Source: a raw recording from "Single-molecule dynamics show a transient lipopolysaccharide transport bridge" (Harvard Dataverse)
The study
The authors film single dye-labelled subunits (LptA, B, C, D or E) of the machine that carries LPS from the inner to the outer membrane, in bacteria inferred to be live Escherichia coli. Some recordings test blocking LPS synthesis with an LpxC inhibitor.

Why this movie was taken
It is one of several untreated controls for LpxC inhibition; no stimulus is recorded. Yellow to white is LptB, the cytoplasmic ATPase of the inner-membrane complex (tag and dye unknown; subunit inferred from strain numbers). Blue is cell bodies from one inverted phase-contrast still taken about 21 s earlier and repeated in every frame, so it cannot show change and may be offset. TIRF lights only the cell side next to the coverslip. 150 frames, 0.10 s apart, 0 to 15.2 s, start of a 51 s recording; 30.7 µm spot-rich crop, 0.080 µm per pixel. Smoothed, static background subtracted, fixed contrast, no bleach or drift correction. Spots may vanish by bleaching, blinking or leaving the lit zone; some may be dye on the glass. Brightness and spot counts cannot be compared between movies.

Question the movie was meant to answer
How do single LptB spots move or stay put in untreated cells, for comparison with LpxC-inhibited cells?

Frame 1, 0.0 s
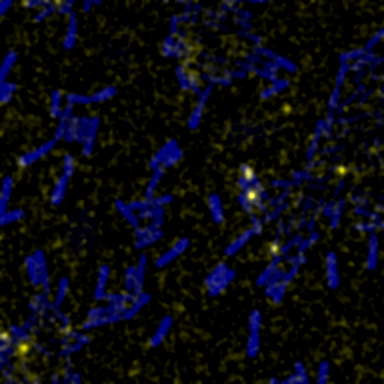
In these rod-shaped bacteria, inferred to be E. coli, LPS is finished at the inner membrane and must cross the periplasm to reach the outer surface. From other work, two LptB subunits sit on the cytoplasmic side of LptFG and burn ATP to drive LPS extraction; LptC and a chain of LptA carry it across to LptDE in the outer membrane. LptB touches only the inner-membrane end, so its motion can report on the whole machine: a complex bridged to slow-moving LptDE should stay put, an unbridged one should wander in the inner membrane, and free cytoplasmic LptB would probably blur out. These untreated cells, with LPS synthesis uninhibited, give the baseline for asking whether LPS supply affects bridging.

At this moment, distinct LptB spots are sparse, and most cells show none. One small cell cluster holds two bright signals: a compact spot, as expected for a slow molecule or small group, and one stretched lengthwise, which could be two neighbours or movement during exposure. Other spots lie over crowded cells at the lower left, while one sits well away from any cell outline and may be dye on the glass. One frame cannot separate held from mobile LptB; persistence in place will.

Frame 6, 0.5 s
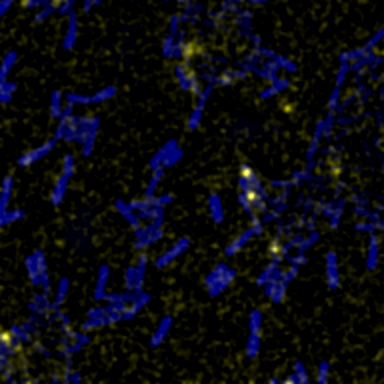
Some LptB is already behaving as though held, and some only as though confined. In the small cell cluster the lower spot keeps its place to within about 0.1 µm for all six frames, while the upper one, now compact rather than stretched, ranges over about 0.35 µm. A spot over the cells just below also persists in place. A freely diffusing inner-membrane complex would typically be expected to cover several tenths of a micrometre in this time, so bridging to LptDE is a plausible anchor for the lower signal, but half a second is short and crowding or a slow cluster could look the same. The upper signal's range is large enough for slow, confined motion.

Another signal, over the crowded cells farther right, dims and reappears about 0.4 µm away, perhaps a mobile LptB, though it is too faint to be sure it is one molecule. The bright spot at lower left slides about 0.4 µm while it dims from 0.4 s and is faint by 0.5 s; a neighbour about 1.5 µm away, visible all along, brightens as it goes. Slow motion ending in dye loss or in faster movement would both fit. The spot away from cells stays put, so immobility alone does not prove bridging.

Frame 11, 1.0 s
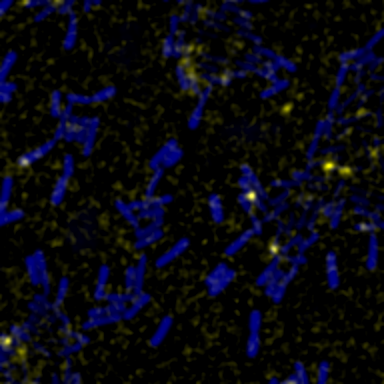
Some LptB remains held for a full second. In the small cell cluster the lower spot barely shifts across all frames, and the spot over the cells just below stays within about 0.1 µm. The longer dwell fits complexes anchored through the bridge to LptDE better than free diffusion in the inner membrane, though a slow cluster could do the same. The off-cell spot is just as still, so stillness cannot yet identify the anchor.

The cluster's upper LptB signal jitters by about 0.2 µm, dims to a faint trace by 0.9 s and is gone by 1.0 s without visibly moving away, so bleaching or blinking is likelier than release.

Over the crowded cells at right, two LptB signals lie about 0.8 µm apart at 0.6 s and 1.2 µm apart at 0.7 s. The left one then stays within about 0.15 µm, while the right one moves off in small steps, about 0.4 µm by 1.0 s. A held complex beside a slowly mobile one is a possible reading. However, seeing two signals weakens my earlier single-mover suggestion, because neighbours blinking in turn could mimic a jump.

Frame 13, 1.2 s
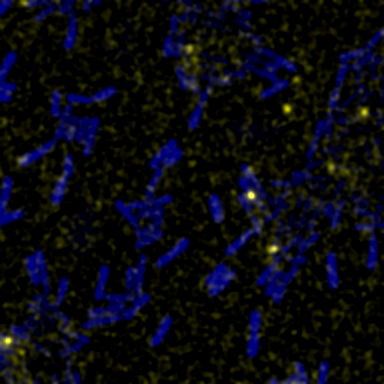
The steadiest LptB is still held while other signals come and go, as expected if only some complexes are anchored. In the small cell cluster, the lower LptB keeps its position to within about 0.1 µm. The one over the cells just below also stays, and its dip at 1.1 s is no larger than its usual frame-to-frame noise, so it gives no sign of blinking or exchange of the protein. Bridging to LptDE remains a plausible anchor, but the equally still off-cell spot shows that this is not proven.

Over the crowded cells at right, both LptB signals weaken sharply by 1.1 s. By 1.2 s the left one is faint, 0.2–0.3 µm away, and the right one has nearly gone. Neither visibly travels off, so blinking or partial bleaching is likely, though faster motion smearing the light would also dim them. The left one's hold therefore looks brief, which makes stable capture less convincing. Farther up the same group, another LptB signal brightens while shifting about 0.3 µm, as a slowly moving complex would, although dye fluctuation could account for the brightening.

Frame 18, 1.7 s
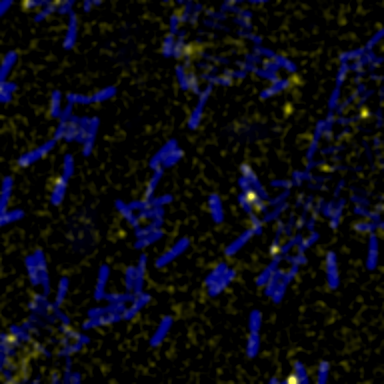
LptB in one cell group now behaves in two ways, a held molecule beside a less settled one. The cluster's lower LptB stays within about 0.1 µm for another half second, consistent with a bridged complex. Near the cell tip, signal is faint and stretched at 1.3 s, sharpens into a spot at 1.4 s, vanishes, then returns faintly by 1.7 s about 0.6 µm away. This could be a mobile inner-membrane complex that sharpens when it pauses, or separate blinking molecules. If it is the earlier upper signal, bleaching did not end it.

In the crowded group, the left LptB recovers and shifts only about 0.4 µm over 0.5 s, so its hold was longer than I suggested; slow, confined motion fits. Farther up, another LptB dims and returns in place, as blinking would.

A bright LptB lights at 1.3 s over cells at the crop edge and then barely moves. It had already flashed within about 0.3 µm of there around 0.5 and 0.9 s, so dye recovery or re-entry into view of a molecule already there is likelier than a fresh capture. The off-cell spot remains equally still.

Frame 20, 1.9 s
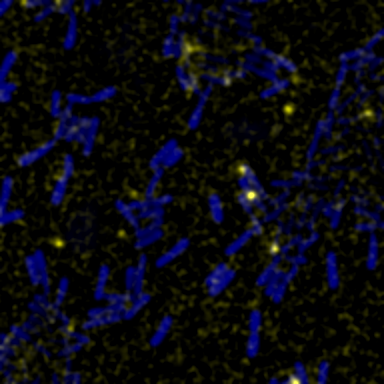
LptB near the tip of the small cell group is still moving as its signal returns. The light brightens at 1.8 s but shifts outward by about 0.35 µm between 1.7 and 1.9 s, so it is not yet settled. A mobile inner-membrane complex slowing at the cell end would sharpen its light this way, but dye recovery, movement into the lit zone or a second molecule would look much the same. The cluster's lower LptB and the one over the cells just below shift by less than 0.1 µm, so long holds continue.

In the crowded group, the left LptB is lost by 1.8 s with no visible departure, leaving blinking, bleaching or fast motion. The one farther up dims and stretches while shifting about 0.3 µm, perhaps loosely confined motion.

A bright signal appears at 1.9 s more than 1 µm from any cell outline. Stray dye on the glass is plausible, another warning that sudden appearance is not capture.

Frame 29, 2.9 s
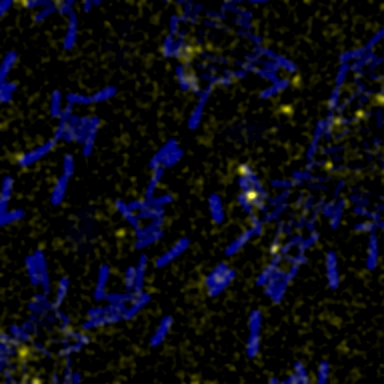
LptB at the tip of the small cell group now looks confined rather than rigidly held. It stays within about 0.2 µm of one place for another second, dimming by 2.4 s and brightening by 2.7 s, but its position scatters by about 0.1 µm, some three times more than the cluster's lower LptB. A complex on a loose tether, or one penned in by the cell pole, would move like this. Because the light rises and falls without travel, the earlier sharpening is weaker evidence for slowing. The cluster's lower LptB and the one over the cells just below remain fixed, extending their holds to nearly 3 s.

In a neighbouring compact cell group, LptB appears brightly by 2.0 s, stays within about 0.15 µm, and fades in place by 2.7 s. Its loss looks like bleaching or blinking, not release, so its bound lifetime could be longer.

In the crowded group, the upper LptB sharpens, then shifts about 0.6 µm between 2.4 and 2.8 s. It dims but stays visible at places in between, which favours one slowly moving complex over two neighbours blinking in turn, without excluding them.

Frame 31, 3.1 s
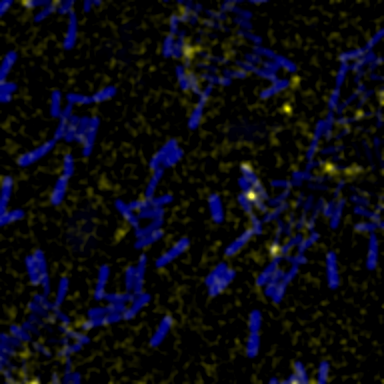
LptB at the tip of the small cell group loosens slightly or flickers after its hold. Its spot brightens in place at 3.0 s, then by 3.1 s is dimmer, stretched and shifted about 0.2-0.3 µm. An inner-membrane complex moving during the exposure would smear its light this way, but the shift is close to its earlier jitter, so one frame does not show release from a bridge. The cluster's lower LptB and the one over the cells just below remain fixed past 3 s, still as expected for anchored complexes.

In the crowded group, one upper LptB signal fades in place by 3.1 s while a neighbour weakens without travelling, favouring dye loss or blinking. Farther down, another LptB stays within about 0.2 µm and brightens. A faint, elongated patch appears beside it at 3.1 s, possibly mobile LptB blurred by its motion, or just background.

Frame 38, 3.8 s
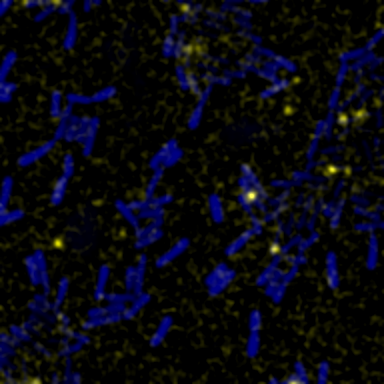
LptB in the crowded group at right now moves as well as flickers. A signal next to the upper LptB returns at 3.3 s, shifts about 0.4 µm by 3.5 s, is nearly lost at 3.7 s and is back at 3.8 s about 0.6 µm from where it began, always farther along the same way. An inner-membrane complex that is not firmly bridged could creep like this while its dye blinks, though a row of neighbours lighting in turn could mimic it. The lower LptB dims at 3.3 s and recovers in place, as a blinking dye would. The elongated patch beside it recurs by 3.4 s and sharpens by 3.7–3.8 s, making pure background less likely; slowing or dye recovery could explain it.

At the small cell group's tip, LptB fades by 3.2 s and returns only weakly near the same place, giving no evidence of release. The two long-held LptB signals remain fixed, still compatible with bridging. The off-cell signal that flashed at 1.9 s brightens again at the same spot from 3.6 s, probably blinking dye on the glass, so flicker plus stillness alone cannot identify a bridged machine.

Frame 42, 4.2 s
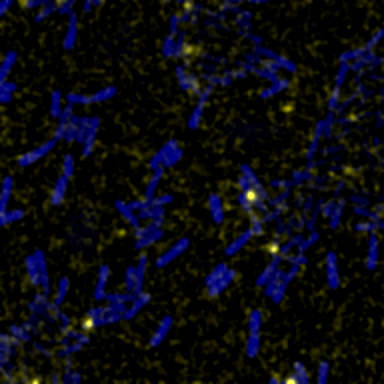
LptB in the crowded group continues what may be real travel rather than flicker. The left of two upper signals, about 1.3 µm apart at 3.8 s, shifts toward its neighbour in successive steps, roughly 0.8 µm more by 4.2 s, while the neighbour fades. An inner-membrane complex not bridged to LptDE could wander like this, and the many places in between make one moving molecule the simpler reading, but unequal blinking of close molecules could also mimic the shift.

The lower LptB brightens at 3.9 s, dims in place and is gone by 4.1 s, so dye loss is likelier than release. Its neighbour, the former elongated patch, stays faintly in place about 1.4 µm away, favouring a separate, slow molecule.

At the end of a lower-left cell group, LptB appears at 3.9 s and then stays within about 0.1 µm; capture, dye recovery or entry into the lit zone would all fit. The two long-held LptB signals pass 4 s unmoved. An off-cell spot at left vanishes in place by 4.0 s, showing that sudden loss need not mean unbinding.

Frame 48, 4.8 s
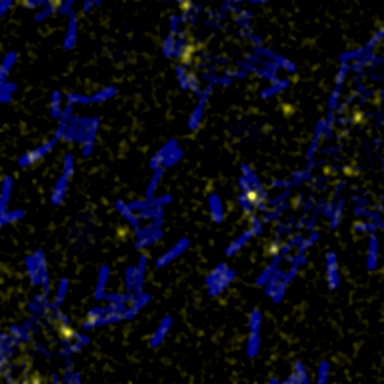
LptB at the end of the lower-left cell group ends its short hold without visibly leaving. It stays bright through 4.3 s, dims almost in place at 4.4 s and is lost by 4.5 s, so bleaching or blinking is likelier than release; a faint signal within 0.5 µm by 4.8 s could be dye recovery. A brighter LptB over neighbouring cells builds in place from 4.7 s. It lies nearly 2 µm away and glows faintly there while the first is fading, so a separate molecule fits better than a jump.

In the crowded group, the possible traveller slows. It rests at 4.3–4.6 s, stretched at 4.5 s, then shifts about another 0.3 µm and is compact by 4.8 s where its neighbour had faded. One slowing complex, now some 1.7 µm from where it lit up at 3.3 s, could explain this, as could the neighbour's dye recovering. Lower down, two LptB signals about 1.8 µm apart flicker without approaching each other, favouring separate, slow molecules.

The cluster's long-held LptB stays put, and the one below is equally steady, still compatible with bridging. Two off-cell spots are equally still.

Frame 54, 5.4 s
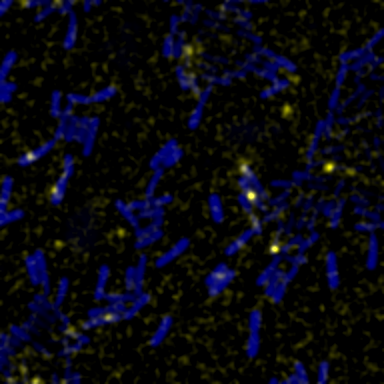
LptB light shifts along the lower-left cell group, but two molecules explain it better than one traveller, while anchored LptB persists elsewhere. The faint signal at the end of that group brightens at 4.9 s, and at 5.0 s it shares the cell with a second faint signal about 1 µm farther along. Both fade, and a compact spot lights near the second site by 5.3 s. Because both places are lit at once, no single complex need have crossed between them, although one moving very fast within an exposure cannot be excluded. The brighter LptB nearby collapses in place at 4.9 s and partly returns at 5.2 s, as blinking would.

At the small cell group's tip, LptB lights up abruptly at 5.2 s. Recovery of the earlier molecule, a new arrival or capture all remain possible. The cluster's lower LptB stays fixed past 5 s, and so does the one below.

In the crowded group, the possible traveller fades in place by 5.0 s. Lower down, the left LptB brightens while wandering about 0.5 µm, fitting slow or confined motion.

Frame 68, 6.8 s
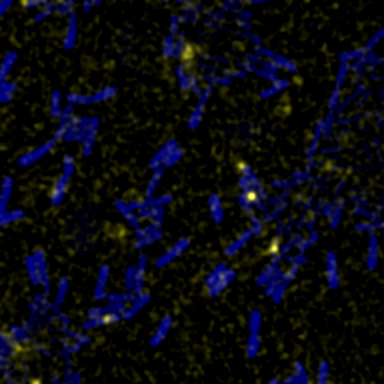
LptB at the new site in the lower-left cell group wanders within a small territory instead of settling. Apart from dropping out at 5.9 s, it keeps shifting back and forth over about 0.7 µm along the cell, with a scatter several times that of the cluster's fixed LptB. A complex that is not bridged but is penned in by its surroundings would do this; in other work the inner-membrane protein TonB also moved only within a patch of about 0.27 µm radius [PMC5147803]. Two neighbours lighting in turn could look similar.

At the small cell group's tip, LptB vanishes at 5.6 s, flickers at 5.9 s and is bright again by 6.6 s within about 0.4 µm. Repeated recovery at one place favours a blinking dye on a confined complex over release and recapture. The cluster's lower LptB stays fixed, and the one below holds both its place and its average brightness. In the crowded group, the right of two LptB signals keeps recurring at one place, while the left one wanders over about 0.6 µm without reaching it.

LptB in an upper-left cell fades where it stood by 6.6 s, probably dye loss, since an off-cell spot also dims in place.

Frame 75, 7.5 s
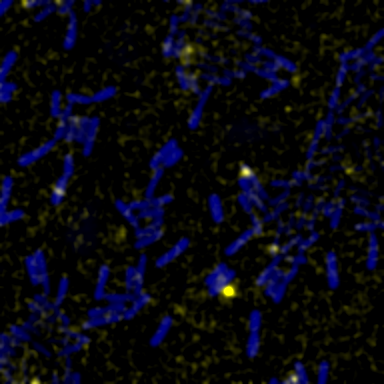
One of the two longest-held LptB signals ends after nearly 7 s, and probably its dye failed rather than its anchor. The small cluster's lower LptB is bright at 6.8 s, gone by 6.9 s and still dark at 7.5 s, with no visible departure. Loss within a single frame fits one bleaching or long-blinking dye, although the spot is too bright for the display to show whether it had dimmed in an earlier step; release into fast motion or out of the lit zone cannot be excluded. Its hold is therefore a minimum.

At the tip, LptB also goes dark at 6.9 s, returns weakly at 7.3 s and brightens by 7.5 s about 0.6 µm from its 6.8 s position. That exceeds its earlier jitter, so loosely confined motion or a second molecule now fits better than one rigidly anchored complex. The LptB just below the cluster, in place for just as long, carries on unmoved, still compatible with bridging.

At the edge of a compact cell group, a faint signal from 7.3 s flares at 7.5 s without moving, as dye recovery, arrival or glass-bound dye could all do. The lower-left LptB fades in place by 7.3 s.

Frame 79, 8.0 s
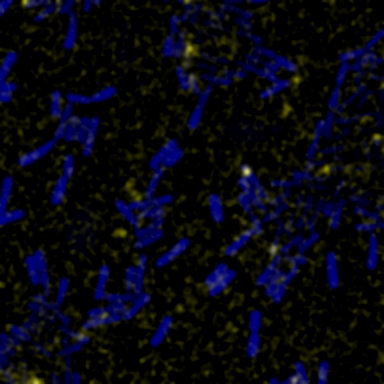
LptB at the tip of the small cell group has settled again, staying within about 0.2 µm through 8.0 s while its brightness wavers. A bridged inner-membrane complex would hold like this, but a second, stationary LptB at the new site would too. This stillness therefore weakens the loosely confined motion I favoured at 7.5 s.

The flare at the edge of the compact group is still bright in place at 7.7 s and gone by 7.8 s. So brief and bright a signal is poor evidence for capture; several dyes, or stray dye briefly on the glass, could explain it. A fainter LptB signal inside that group, about 1.3 µm away, is already present during the flare, so it is not the same molecule having moved.

The long-held LptB below the cluster weakens at 8.0 s without shifting more than about 0.1 µm, and it remains visible; one such dim frame is within its usual noise and is not a loss. At left, LptB near one cell's pole fades in place by 7.9 s, which suits bleaching or dye fluctuation better than release.

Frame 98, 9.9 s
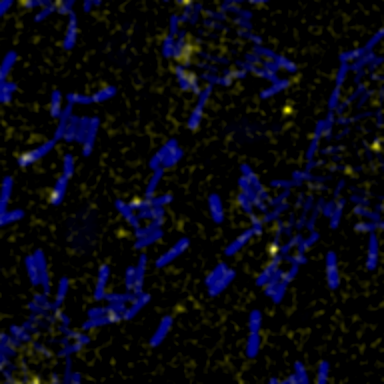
LptB in the small cell group moves again, so my 8.0 s preference for a settled molecule was too strong. It slides about 0.6 µm away from the tip between 8.0 and 8.4 s through several places in between, rests there to 8.6 s and is about 0.5 µm back toward the tip by 8.8 s. It is dark from 8.9 s, flashes near the tip at 9.4–9.5 s and goes dark again. Slow, confined motion in the inner membrane fits this gradual path better than a neighbour lighting up, and the flash suggests a blinking dye or a second molecule.

In the central group, LptB passes from mobile to still. It wanders about 0.6 µm between 8.3 and 9.2 s, then stays within about 0.1 µm to 9.9 s. Capture onto a bridge to LptDE would look like this, but so would a pause or a second molecule taking over.

The LptB just below the cluster stays within about 0.1 µm to 9.9 s. If it is one molecule throughout, this hold is nearly 10 s, as bridging would allow. The equally fixed off-cell spot keeps glass-bound dye possible. In the compact lower-left group, LptB shifts back and forth over roughly 0.9 µm, suggesting unbridged but confined wandering, or alternating neighbours.

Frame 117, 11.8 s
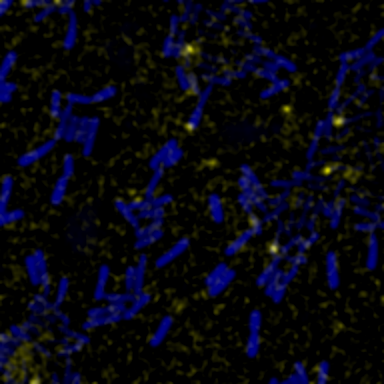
In the crowded group at right, two LptB signals turn up and then stay nearly still. The upper is seen by 10.8 s, shifts about 0.4 µm by 11.2 s, then holds loosely within about 0.2 µm. The lower sharpens by 11.2 s and stays within about 0.1 µm. Inner-membrane complexes slowing onto a bridge to LptDE could do this, but neither visibly arrives, so dye recovery is as likely. At the same group's outer edge, LptB is bright, lost at 10.2 s, bright in place at 10.5 s and lost by 10.8 s; blinking explains this better than release and recapture.

LptB in the central group keeps its new place to about 11.4 s, dimming at 11.1 s and recovering there, so its hold lasted about 2 s; it then shifts about 0.4 µm as it weakens. A brief capture followed by loosening would look like this, as would a pause or a change of molecule. The bright LptB over the group's lower cells stays within about 0.1 µm throughout, compatible with bridging.

At a left-hand cell pole, LptB spreads and wavers within about 0.5 µm before fading by 11.8 s, perhaps confined motion. The off-cell spot flickers without moving, so glass-bound dye remains a caution.

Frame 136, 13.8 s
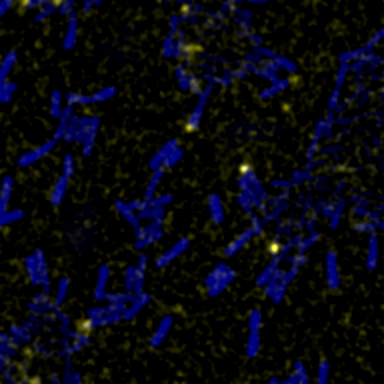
LptB in the crowded group at right does not keep the stillness I described at 11.8 s. The upper signal shifts, goes dark from 12.2 to 12.7 s, then returns and moves on in steps, lying about 1 µm away by 12.9–13.2 s before it is lost. A wandering inner-membrane complex fits, though after so long a gap neighbours lighting in turn fit too. The lower one holds within about 0.1 µm to 12.6 s and is gone by 12.8 s without moving; a flickering signal nearly 2 µm beside it was already visible at 12.1 s, so it did not jump there.

At the small cell group's tip, LptB returns at 13.3 s, shifts about 0.4 µm outward within 0.2 s while brightening, and then stays within about 0.2 µm. A complex moving into the cell end and slowing could do this, as could dye recovery. The LptB over the cells below remains in place, extending its possible hold to nearly 14 s.

In the lower-left group, two LptB signals 3 µm apart coexist at 12.9 s, so the one at its edge by 13.8 s need not have travelled from the brighter one. A central cell's polar LptB disappears and returns in place, as blinking would.

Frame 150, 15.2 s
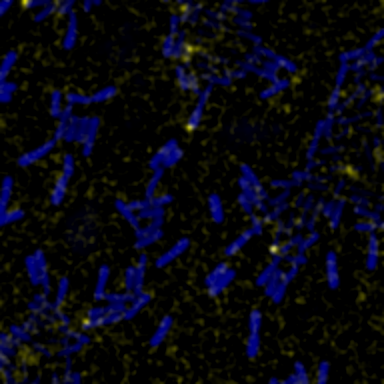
The LptB over the cells below the small cluster has now lasted the whole 15 s. It is visible in every frame, its position scatters by only about 0.04 µm, and its average brightness neither steps down nor fades, so its dips are noise and not blinking. If this is one molecule, such a hold suits an inner-membrane complex bridged to LptDE, but an off-cell spot is just as fixed, dropping out at 14.7 s and returning faintly where it was, so glass-bound dye remains possible.

At the small cluster's tip, LptB stays within about 0.2 µm while bright to 14.7 s and is gone by 15.0 s with no visible departure, favouring bleaching or blinking over release. The central cell's polar LptB is dark from 14.0 s and reappears in place at 15.2 s, again as a blinking dye would.

At the lower-left group's edge, LptB wavers within about 0.5 µm, fitting a loosely confined complex. Overall, these untreated cells show long holds and some probable wandering, but dye loss hides true binding times.

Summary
LptB's ATPase activity, known from other work, powers LPS extraction from the inner membrane. LptC and LptA then bridge to LptDE, so bridged LptB should move little and unbridged LptB should wander. In other work an inner-membrane protein, TolA, took on the restricted mobility of outer-membrane proteins once a bridge coupled it to them [PMC5852019]. In these untreated cells, some LptB stays put. In the small cell cluster, the lower LptB holds its place to about 0.03 µm from 0 to 6.8 s, then is dark by 6.9 s without visibly leaving, as one dye bleaching or entering a long dark state would look. Over the cells just below, an LptB signal keeps its place and its average brightness for all 15.2 s. Other LptB is less settled. In the crowded group a signal advances about 1.7 µm between 3.3 and 4.8 s, and another shifts about 1 µm by 13.2 s, probably as unbridged complexes wander. In the lower-left group LptB ranges over 0.7–0.9 µm. In the central group it wanders to 9.2 s and then holds for about 2 s. At the small cluster's tip, LptB repeatedly goes dark and returns nearby, and slides about 0.6 µm between 8.0 and 8.4 s. Most losses happen in place, so dye loss or blinking is likelier than release.

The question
The movie answers partly. Long-held LptB is clear: compare the small cluster's lower signal at 0.0, 1.9 and 4.2 s, and the signal below it from 0.0 to 15.2 s, faint but in place at 8.0 s. Mobile LptB is probable, because the shifts at 2.4–2.8, 3.3–4.8 and 8.0–8.4 s pass through places in between; neighbours lighting in turn could still mimic travel, and fast molecules may blur out. The movie cannot give the held fraction or true binding times. Off-cell spots are equally fixed, so stillness does not prove bridging. Signals that recur at one place in nearly every frame also occur in a recording of inhibitor-treated cells, so the comparison needs counts of held and mobile LptB from many cells. By itself the movie says nothing about LPS supply, although LpxC inhibition is known to cause loss of LptA and LptD [PMC8727689].

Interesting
1. LptB recurs at cell ends: the small cluster's tip (0.0, 1.9, 8.0, 13.5 s), the lower-left group's end (4.2 and 15.2 s, about 0.3 µm apart) and a central cell's pole (15.2 s). This could mean polar retention or trapping; low confidence, since the outlines may be offset and these are few examples. Test: map many spots onto simultaneous cell outlines, against a freely diffusing membrane protein.

2. The 15 s signal never goes dark and shows no bleaching step, while many other signals here blink or vanish within seconds. It could be one unusually durable dye on a bridged complex, several dyes replacing one another, or glass-bound material; low confidence. Test: follow it through the rest of the recording and count bleaching steps, with untagged cells and bare glass as controls.

3. LptB in the central group changes from wandering over about 0.6 µm (8.3–9.2 s) to holding within about 0.1 µm, and at the small cluster's tip it alternates between holds and slides. Bridging and release could do this, as could confinement or two molecules; low confidence. Test: film LptB with labelled LptD, using a longer-lived dye, and ask whether holds coincide with LptD and shorten after LptA depletion.

